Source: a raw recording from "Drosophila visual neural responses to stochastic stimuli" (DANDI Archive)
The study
The authors alter ion channel expression in single cell types of the fly motion-detection circuit and ask how the timing of inputs to the direction-selective T4 (light-edge) and T5 (dark-edge) cells relates to their speed tuning. Tm3 is one of the excitatory inputs to T4.

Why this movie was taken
It is one recording of many, across manipulated flies and genetic controls, and was not chosen for what it shows. A living female fly carries RNAi against the potassium channel slowpoke in Tm3; T4 and T5 express GCaMP6f, which brightens as calcium rises (930 nm excitation). Left: fluorescence, fixed contrast. Right: dF/F against each pixel's 25th percentile, black -36.9%, white +792.2%. The clip is the first 780 of 12762 raw frames, 4 averaged per frame, about 0.31 s apart, 0 to 59.69 s (assuming 13 Hz; a header says 3 Hz). The session used visual stimuli, but what was shown here, and when, is not stored. No scale; orientation may be rotated or mirrored. Averaging and smoothing hide fast or fine events; stored motion correction can leave jumps and black margins; stripes or uniform flicker are probably stray stimulus light.

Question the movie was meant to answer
How do T4 and T5 calcium signals behave during visual stimulation when slowpoke is targeted in Tm3?

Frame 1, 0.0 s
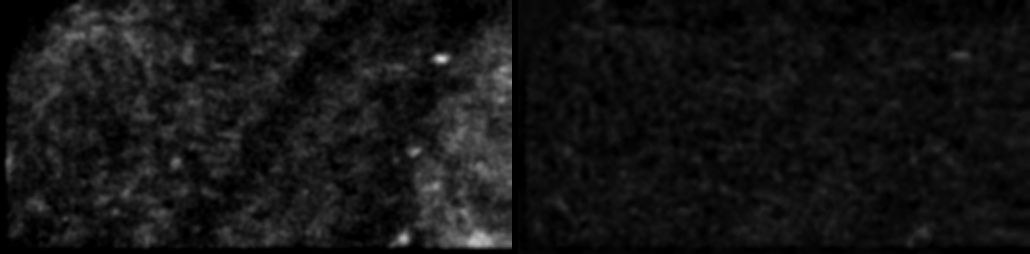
T4 and T5 neurons are the fly's first strongly direction-selective cells. T4 dendrites in the medulla compare excitation from Mi1 and Tm3 with offset inhibitory inputs, so a light edge moving the preferred way drives them best; T5 does the same for dark edges in the lobula, using other Tm inputs. In other work, both send axons to the lobula plate, where T4 and T5 of one preferred direction share one of four layers (PMC6338461). Slowpoke is a calcium-activated potassium channel that helps repolarize neurons, so knocking it down in Tm3 probably prolongs or reshapes the excitation reaching T4 and could shift its speed tuning. T5, lacking major direct Tm3 input, is a partial internal comparison.

The T4/T5 population is now close to its resting calcium level: GCaMP6f glows weakly through the neuropil, and dF/F is nearly flat. One side holds denser, brighter tissue with a few compact spots beside it, perhaps axon terminals or swellings. Its rounded, packed texture suggests the T4/T5 cell-body layer, which lies in the cortex behind the lobula plate (PMC6338461), at least as much as neuropil. A darker band crosses the dimmer tissue. Most of this brightness is absent from dF/F, so it reflects indicator density or resting calcium rather than a response; the slight rise at the brightest spots probably reflects a small tissue shift. Layers and T4 versus T5 cannot be assigned from this frame, and whether a stimulus is on is unknown.

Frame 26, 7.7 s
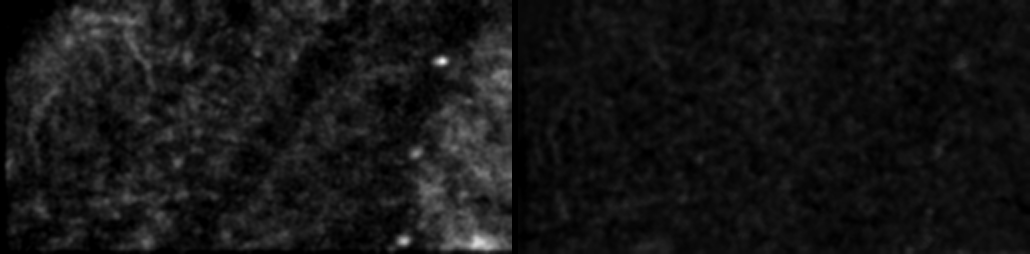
The T4/T5 population stays near rest, with no coordinated calcium rise across the neuropil. Two places change slightly. A thin, branch-like process near the curved margin of the dimmer neuropil becomes clear by about 1 s, is strongest around 2.5 s, and fades in dF/F by about 5 s while remaining faintly visible in fluorescence. A small group of fine neurites near the upper edge, beside the darker band, rises weakly at about 3 s and again, more sharply, at 6.8 s, then is gone by 7.7 s. These neurites could be carrying small calcium signals, but a slight drift in depth bringing them into the focal plane would look the same; the brevity of the 6.8 s rise favours a local transient a little more.

The compact bright spots keep glowing without a lasting dF/F rise, so they probably hold a lot of indicator or have high resting calcium. Stray light outside the tissue also stays steady, so screen brightness probably did not change. This quiet fits no effective motion stimulus, or one outside these cells' receptive fields, and says nothing yet about slowpoke knockdown.

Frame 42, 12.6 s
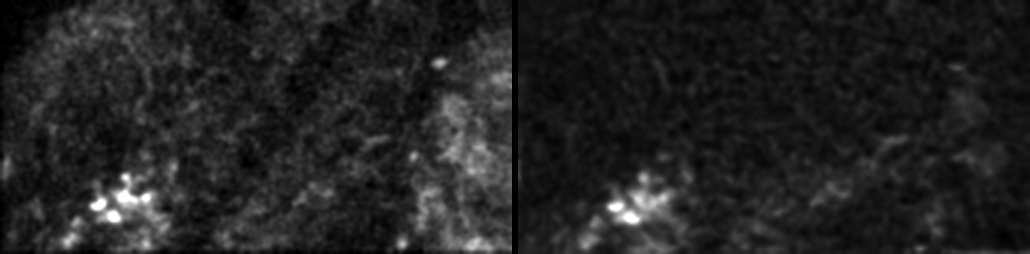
A local group of T4/T5 neurites has now gone from near rest to a strong calcium response. Faint puncta appeared in the lower part of the dimmer neuropil from about 9 s and strengthened by 11.7 s. By 12.6 s a tight cluster was brilliant in both fluorescence and dF/F, its brightest points almost eight-fold above baseline. This is too large and confined to be drift. Separate hot points suggest neighbouring terminals or dendritic segments firing together, as expected if an effective edge reached their shared receptive field. The background outside the tissue, probably stray light from the screen, has been climbing gradually since about 9 s, and climbs at the same time in five other flies' recordings. A light edge sweeping across the screen would do this, so T4 is the likelier responder, although no stored stimulus record confirms it.

Weaker calcium rises appear at the same time in an oblique strip beyond the cluster and in patches of the denser tissue, possibly other compartments of the same pathway. The thin neurite from my last note reappeared at 8.6 s, when the tissue also shifted, which favours displacement over calcium there. Without matched stimulus times, neither onset nor size can be credited to slowpoke knockdown.

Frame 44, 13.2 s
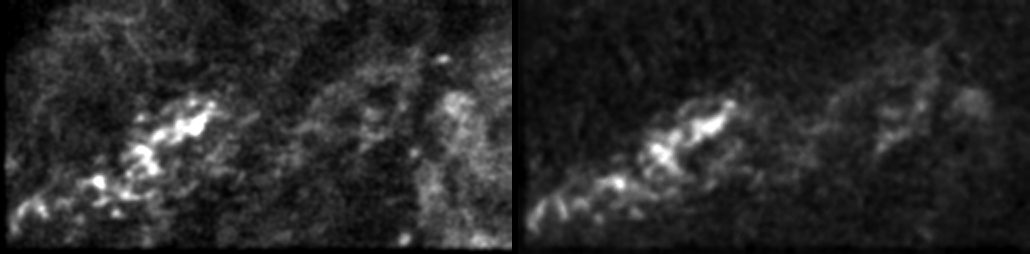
The calcium response has spread from a compact cluster into a continuous oblique band of T4/T5 neurites. At 12.9 s, more points in the original cluster became strong and neurites on both sides joined in. By 13.2 s, activity was strongest further along the band, toward the denser tissue, while several of the first puncta had dimmed. Because these neuropils map visual space retinotopically, an edge crossing neighbouring receptive fields could recruit cells in this order, with earlier responders decaying behind it. Recruitment in both directions means it is not a simple one-way wave, however, and a depth shift could contribute to the quick dimming, since the tissue moved slightly.

A weaker, branching response appears across the rest of the dimmer neuropil. In the denser tissue one rounded unit is brightest at 12.9 s, roughly a cell body in shape and probably a T4 or T5 soma filled by calcium from its active neurites. Stray light is still rising, which fits a light edge and so T4, but relative timing alone cannot identify T4, T5 or a knockdown effect.

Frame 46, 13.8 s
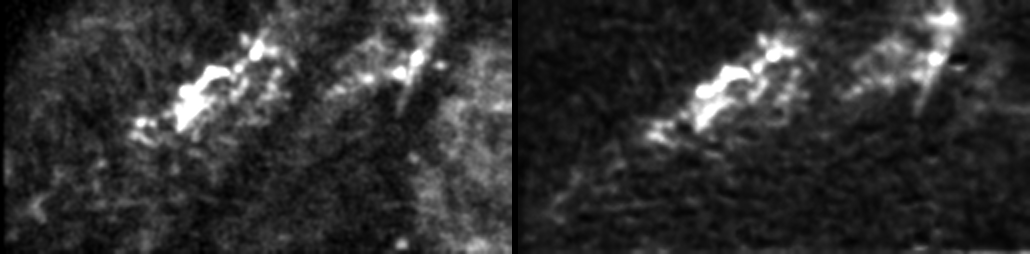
The T4/T5 response is moving along the neuropil rather than simply growing. Neurites at the far end of the oblique band, strong at 13.2 s, are much dimmer by 13.5 s, while the middle intensifies and new puncta further along become brilliant by 13.8 s. A second band, bordering the denser tissue and only weakly active before, lights up along its length at 13.5 s, including a thin, straight process. By 13.8 s its earlier end is dimming and its upper end is strongest.

Both bands thus advance the same way, as expected if one moving edge recruits neighbouring retinotopic columns in two compartments or layers, perhaps dendrites and axon terminals. This strengthens the moving-edge reading over the two-way spread I stressed at 13.2 s, and the still-rising stray light suggests the edge is a light one. The tissue shifted again by 13.5 s, so a depth change could exaggerate the abrupt losses, but it would not easily explain the continued advance. The rounded, cell-body-like unit in the denser tissue has lost about half of its rise.

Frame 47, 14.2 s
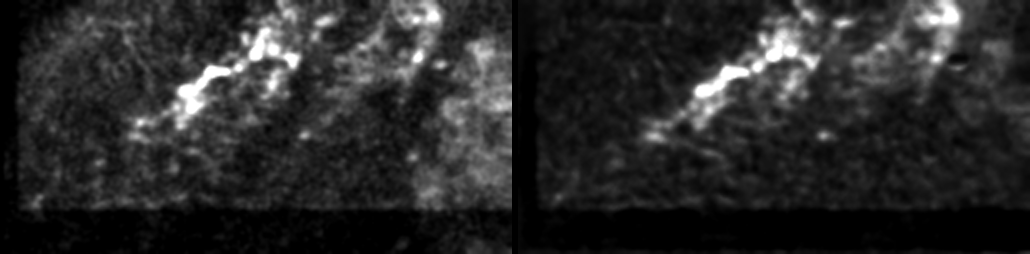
The T4/T5 response keeps advancing in the same direction, now with a long active trail. At the leading end of the first band, a terminal-like swelling that was faint at 13.8 s has become bright, and more puncta have joined beyond it, while the trailing lower edge has dimmed. The middle stays strong, so successive columns overlap in their calcium signals. That probably combines a receptive field several columns wide with GCaMP6f's slow decay, rather than each column responding only briefly.

In the second band, the thin, straight process has faded and the strongest calcium lies at the upper end, where more neurites have joined. Both bands still progress together, fitting one moving edge seen in two compartments.

The brain moved substantially here, leaving a wide empty margin, but the same beaded neurites remain recognizable in place. A depth change could therefore explain some of the dimming, or the isolated new punctum between the bands, but probably not the ordered advance.

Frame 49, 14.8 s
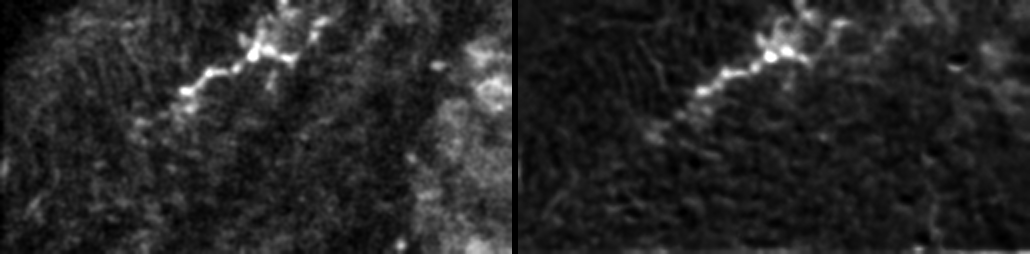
The T4/T5 response is now winding down, with no clear recruitment further along either band. The second band clears first: its upper end, strongest at 14.2 s, has lost about a third by 14.5 s and about two-thirds by 14.8 s. The active edge may have stopped or passed beyond the imaged columns, since this band runs out of view there. The first band decays more gradually, thinning to a beaded chain whose middle and leading swellings last longest.

This difference revises my 14.2 s explanation: GCaMP6f decay alone would not explain the long trail, because calcium signals elsewhere in the same population fall faster. The first band's neurites probably have longer drive, slower calcium clearance or higher peaks, though depth change could exaggerate the second band's loss. The large tissue offset resolves only after 14.5 s.

In the denser tissue, two other rounded units further along have become strong, one peaking at 14.5 s and the next at 14.8 s, while the unit that led at 12.9 s has lost most of its rise. The last shows a ring with a dark centre, so these are probably T4/T5 cell bodies with indicator excluded from the nucleus. Their order runs the same way as the neurite bands, as expected if each soma follows its own column.

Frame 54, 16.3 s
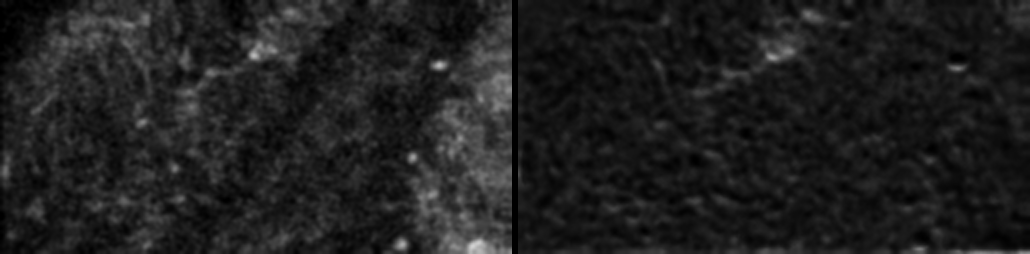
The T4/T5 neurites of the first band are clearing their calcium and returning toward rest, with no new columns recruited. The beaded chain has been falling steadily since about 14 s, its average halving roughly every second: it is about half its peak at 15.1 s and about a fifth at 16.3 s, with the leading swellings lagging. Their apparent hold until 15 s comes largely from the display, whose white limit they had reached, so it is no evidence of continued drive. The blurred dip at 15.4 s is partly tissue movement, since the beads sharpen again at 15.7 s.

The decay is uneven. The lower, earlier-recruited end fades ahead of the two large swellings, but the most advanced side branches are also lost by 15.4 s and do not return. Persistence therefore does not simply follow recruitment order; higher peaks, hidden by the display limit, or slower clearance in the swellings could explain it.

The cell-body-like units in the denser tissue fall as slowly, the last to rise still keeping about two-thirds of its peak at 15.4 s and a quarter at 16.3 s. Whether slowpoke knockdown in Tm3 prolonged this response cannot be judged without stimulus timing and matched controls.

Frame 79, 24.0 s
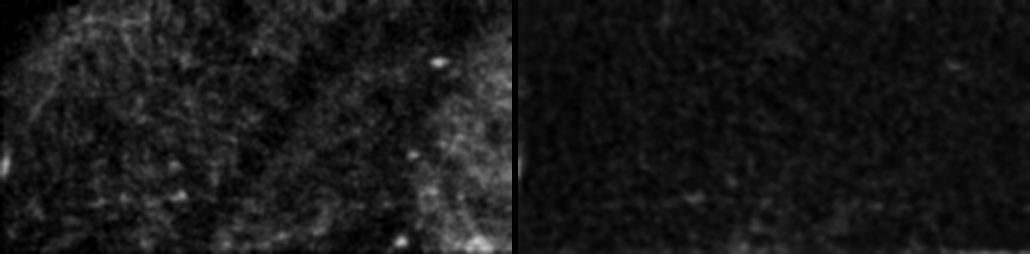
The T4/T5 population falls most of the way back to rest, then shows two weak local rises. The first band's chain is nearly dark by 17.5 s, but its swellings and connecting beads rise again from about 18.5 s, peak near 19.1-19.7 s at about 2.5 times the level before, and fade through 21-24 s. Compact landmarks and the denser tissue do not brighten with it, which favours a second, small calcium rise in these neurites; the field slid sideways slightly at 19.1-19.4 s, so a change of focus is not excluded.

From about 20.5 s a cluster at the lower limit of view becomes active, far from the chain. It roughly doubles by 20.9 s and stays raised, with fluctuations, through 24.0 s, along with fainter puncta nearby. The stray background light, steady until about 21 s, is now falling gradually, as it does in five other flies' recordings. A dark edge beginning to cross the screen would cause that, and would drive T5 rather than T4. The cluster's rise starts at nearly the same time, so it is probably an early, weak response to that edge rather than a depth effect.

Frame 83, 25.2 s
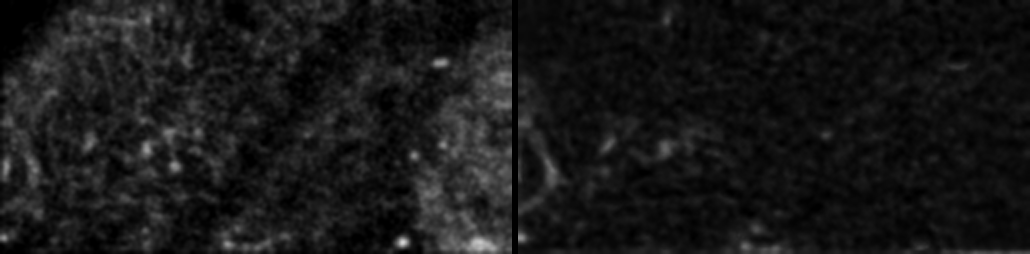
A new, modest calcium rise is starting in the T4/T5 neurites. By 25.2 s a forked process at the outer edge of the dimmer neuropil has appeared in both fluorescence and dF/F, along with several separate puncta further inside. All were near baseline at 24.9 s. The compact landmarks barely move, so calcium is more likely than displacement, though a small depth change is possible. Scattered neurites rising together suggest that an input is reaching several cells at once, but one time point shows no direction of recruitment. Stray light is still falling, so this is probably the dark edge I suspected at 24.0 s reaching further columns, and T5 is the likelier responder.

At 24.3 s a short, branched segment in the dimmer neuropil also brightened, then was gone by 24.6 s. That could be a brief calcium transient or momentary movement.

The cluster at the lower limit of view does not fade; it stays raised and is slightly stronger at 25.2 s. It therefore overlaps this rise rather than preceding it as a separate event.

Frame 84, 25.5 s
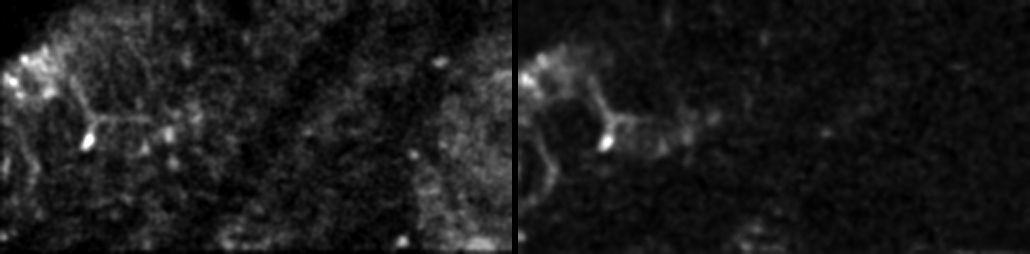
The modest rise from my last note has become a strong, local calcium response in T4/T5 neurites. Within about 0.3 s, a tuft of fine branches and swellings at the outer margin of the dimmer neuropil goes from near rest to bright in both fluorescence and dF/F. Just inside it, a weak punctum at 25.2 s becomes a brilliant swelling on a newly visible Y-shaped neurite. One arm runs toward the tuft and another toward the beaded puncta further inside. Distant compact landmarks hold their places and the rise is large, so calcium entry explains this better than drift.

The connected branches could be one cell's arbor, with depolarization spreading faster than this sampling can order, or several neighbouring cells overlapping in the image. The forked process stays raised without matching the tuft's increase. This group lies away from the first band, so an input may now be reaching different retinotopic columns, though no ordered advance is visible yet.

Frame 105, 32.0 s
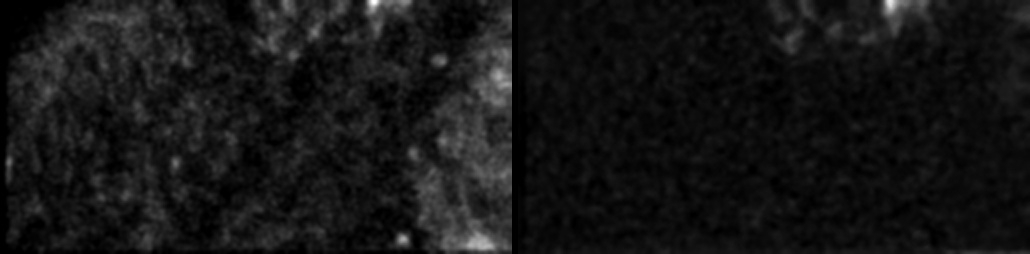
The T4/T5 response at the outer margin runs down over about five seconds while other columns join, and a different group then switches on. The inner arm and its beaded puncta are gone by 26.5 s, whereas the outer arm, now traceable into the tuft, stays active. The tuft and that arm fade by about 29 s, and the swelling lasts longest, leaving a trace at 30.8 s. The swelling and tuft therefore probably belong to one neurite. The swelling halves in about 1.5 s, longer than GCaMP6f's usual decay, suggesting continued drive or slow calcium clearance.

Other neurites respond meanwhile. The cluster at the lower limit of view peaks near 26.5 s. A pair of swellings beside the darker band at the upper edge flares from 26.2 to 26.8 s, and a short process near it peaks at 27.1 s and fades by about 30 s. Stray light has reached its low level by about 26-27 s, so these are probably columns reached late by a dark edge.

By 32.0 s, branches at the upper edge respond strongly around a brilliant spot, while the tuft rests. Stray light is just beginning to rise, so a new, light edge has probably entered, and this is not one continuous sweep from the tuft.

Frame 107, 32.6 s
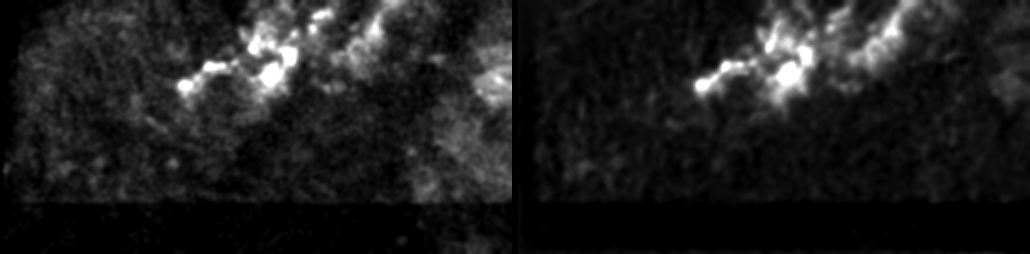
The T4/T5 response is spreading inward from the upper edge of view, recruiting successive neurites within about 0.6 s. The brilliant spot seen at 32.0 s stays bright as the upper end of a second band, which lies nearer the denser tissue and begins to extend inward. A first-band cluster of branches beside it rises strongly by 32.3 s. By 32.6 s the cluster's deepest swelling dominates, and a beaded process on its outer side has gone from faint to brilliant. That process is the same beaded chain that held calcium longest after 14 s.

Parallel advance again suggests one moving edge crossing retinotopic columns in two compartments, but here it runs opposite to the advance at 13.8 s. Stray light is rising again, so this is probably a light edge moving the other way and driving differently tuned T4 subtypes; the shared chain may hold overlapping neurites of both. A large corrected displacement leaves an empty margin at 32.6 s, so depth may alter some intensities.

A rounded unit in the denser tissue rises with this onset. It is not the one that led at 12.9 s but the ring-like one that responded last, at 14.8 s, as expected for a soma near the end where this edge enters.

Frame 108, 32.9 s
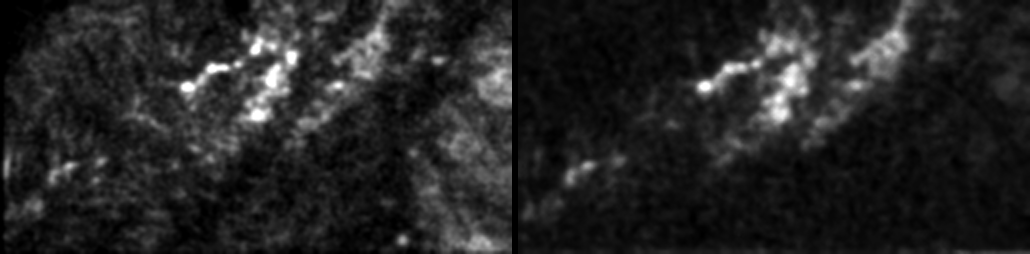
The T4/T5 response keeps moving inward along both bands, with earlier neurites falling behind it. In the first band, the swelling that dominated at 32.6 s has dimmed, while a deeper swelling that was weak is now among the brightest, and faint activity reaches beyond it. The second band has lengthened the same way, adding separate puncta and a diffuse tail below its earlier end. This parallel advance supports one moving edge recruiting neighbouring retinotopic columns in two compartments.

Both active strips lie largely beside, rather than on, those that carried the 13-14 s response: the new pair runs between the two older bands. Opposite sweeps are therefore recruiting partly different neurites, as direction-tuned subtypes would.

A separate chain near the outer margin of the dimmer neuropil, barely raised before, also becomes active well away from the front. It may belong to other columns reached by the same edge, or to an arbor of another T4/T5 subtype. The ring-like unit in the denser tissue is already falling. The empty margin of 32.6 s is now gone, so depth or sharpness could exaggerate the dimming, though less easily the ordered extension.

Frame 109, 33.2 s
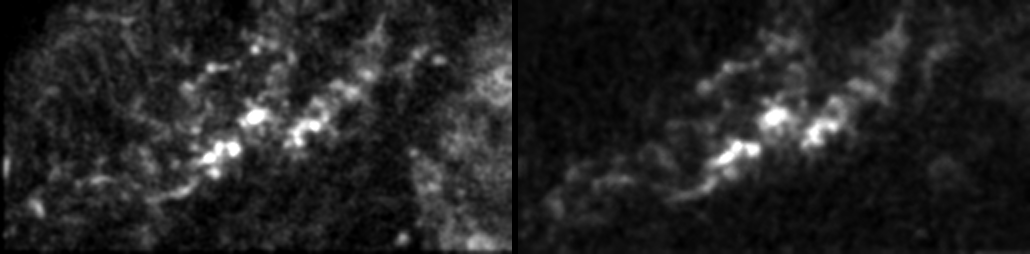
The T4/T5 response is now a narrow front moving inward, with calcium falling quickly behind it. In the first band, the deep swelling stays brilliant while a group beyond it, only faint at 32.9 s, becomes strong, along with a thin process leading further inward. The second band's deepest end lights up as its earlier upper end fades. This continued parallel advance strengthens the reading of one edge crossing retinotopic columns, seen in two compartments.

Behind the front, the outer beaded process and the second band's upper end lose about half of their signal within 0.3 s. Brief drive to each column, ending as the edge passes, would explain this. The same beaded process took about a second to halve after 14 s, so its own calcium clearance cannot have set that slower tail; longer drive probably did. The present loss is near the limit of GCaMP6f, whose calcium dissociates at 1-5 per second at 20 °C in vitro (PMC5138832), so a depth change may exaggerate it.

The chain near the outer margin has already weakened, with only diffuse activity around it. It was probably a separate, brief recruitment. Slowpoke's contribution remains untestable here.

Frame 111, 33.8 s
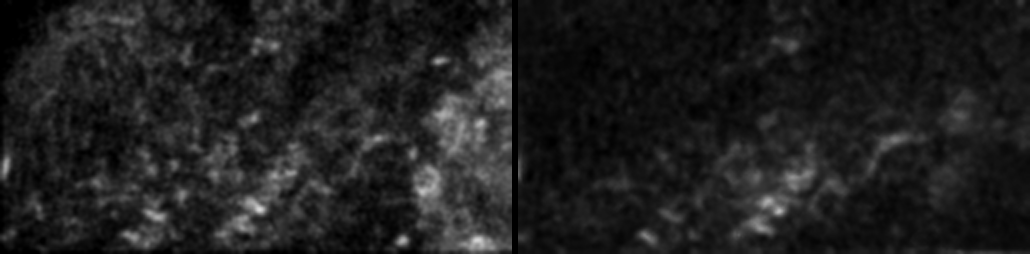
The T4/T5 activity keeps moving inward, with calcium clearing along nearly all of the path it has taken. In the first band, the brilliant swellings fade at 33.5 s while nearby branches and the thin inward process stay active. By 33.8 s these too are mostly gone, leaving modest puncta deeper in, near the limit of view. The second band shifts the same way: its former end dims, and deeper puncta, silent at 33.2 s, become its strongest calcium and are still rising. The shared advance still fits one edge crossing retinotopic columns. The lower peak just now could mean the front lies between strongly responding columns, or weaker drive; a depth change may also sharpen the losses, although landmarks hold position laterally.

A thin process between the second band and the denser tissue also rises. It was active at the very start of the first response, at 12.6-12.9 s, and now comes near the end, as expected if this edge travels the opposite way.

The denser tissue follows the same order. Its upper ring-like unit is fading, and two other rounded units further along rise at 33.5 and 33.8 s, one a clear ring with a dark centre. They are probably different cell bodies with indicator excluded from their nuclei, not one patch responding again.

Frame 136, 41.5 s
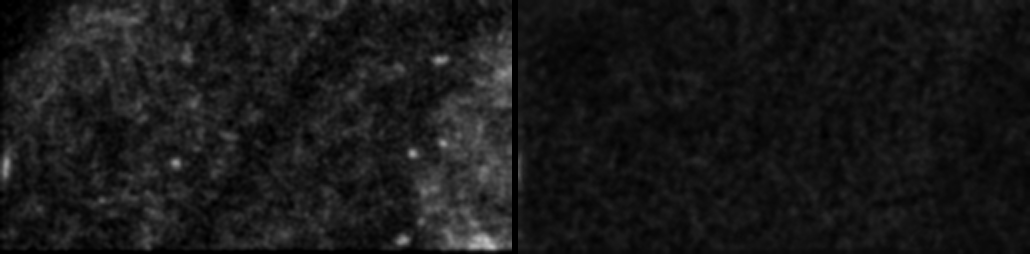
The T4/T5 front makes a last strong step, then the population clears its calcium and rests. At 34.2 s the second band's deepest end, at the lower limit of view, becomes as brilliant as the earlier swellings, nearly eight-fold above baseline, and stays strong at 34.5 s before dropping to a trace by 35.1 s. The weakening at 33.8 s was therefore a gap between strongly driven columns, not a failing response. The first band is already at baseline, and activity ends where the imaged columns end, as expected of an edge leaving view. Each column again clears within about a second, so long tails are not a general property of these neurites. The denser tissue keeps a faint, diffuse rise until about 35 s, strongest in the rounded unit that was recruited last.

Stray light climbs to a plateau by about 37.5 s and then holds, while the neurites stay quiet. Steady brightness alone evidently does not drive them, as expected for motion-selective cells. At 39.1 s a small cluster at that same deep end brightens in both fluorescence and dF/F, and is gone by 39.7 s. With the landmarks and light steady, a brief, local calcium transient is likely, though a depth shift is possible.

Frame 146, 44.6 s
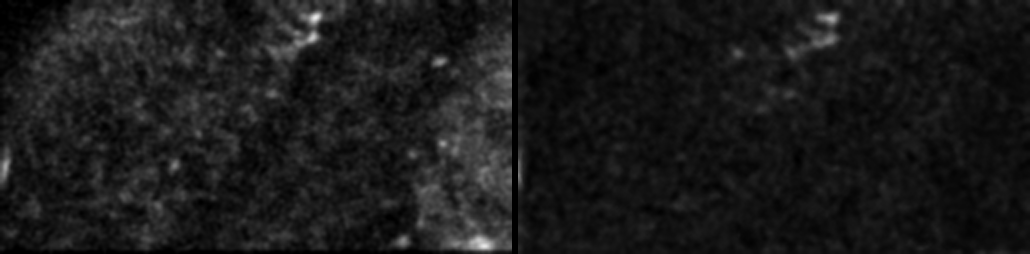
A new calcium response is starting in T4/T5 neurites after about three seconds in which the population stayed at rest. No neurite rises consistently through 44.0 s, but by 44.6 s a branched process with two bright swellings stands out in both fluorescence and dF/F. It lies at the upper edge of view, beside the darker band, where a pair of swellings also flared at 26.5 s. Weaker puncta further inward and toward the outer margin rise with it, so several neurites, perhaps in neighbouring columns, are probably receiving input together. The connected swellings may belong to one arbor.

The inward response at 32 s also began near the upper edge, so an edge may be entering the same part of the retinotopic map; one active time point gives no direction. Stray light, steady since about 38 s, starts to fall at about this time here and in other flies' recordings, so this is probably a dark edge and T5 the likelier responder, as at 25 s. Some compact landmarks dim slightly, suggesting a small depth change, but they hold position and the rise is local, which favours calcium entry. The abrupt start fits the arrival of an effective stimulus; it does not isolate an effect of slowpoke knockdown in Tm3.

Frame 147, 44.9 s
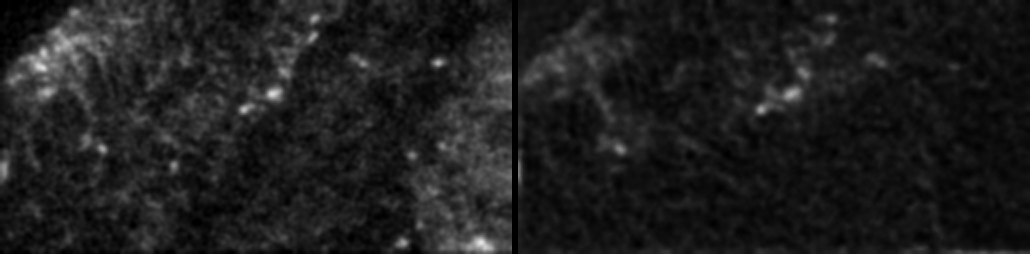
The T4/T5 response moves inward from the upper edge and a second group of neurites at the outer margin switches on, all within about 0.3 s. The two swellings that led at 44.6 s have dimmed, while weak puncta deeper along the same oblique path have become a pair of bright swellings. This supports my suggestion that an edge is again crossing retinotopic columns inward, as at 32 s, and the path runs largely through tissue active then. T4 and T5 axons of one preferred direction share a lobula plate layer (PMC6338461), so a dark edge moving the same way could light up T5 terminals there, if these are terminals. A small spot toward the denser tissue also rises, perhaps the start of the second band.

At the outer margin, many fine branches and swellings brighten together, with thin processes running inward to two bright swellings. This is the same tuft region that responded at 25.5 s and stayed quiet during both large light-phase responses. It may therefore hold neurites driven by dark edges, probably T5. The area is too broad for one obvious neurite, so several arbors probably overlap. The margin's dF/F rise is modest and diffuse, but landmarks hold, which favours calcium over a depth change.

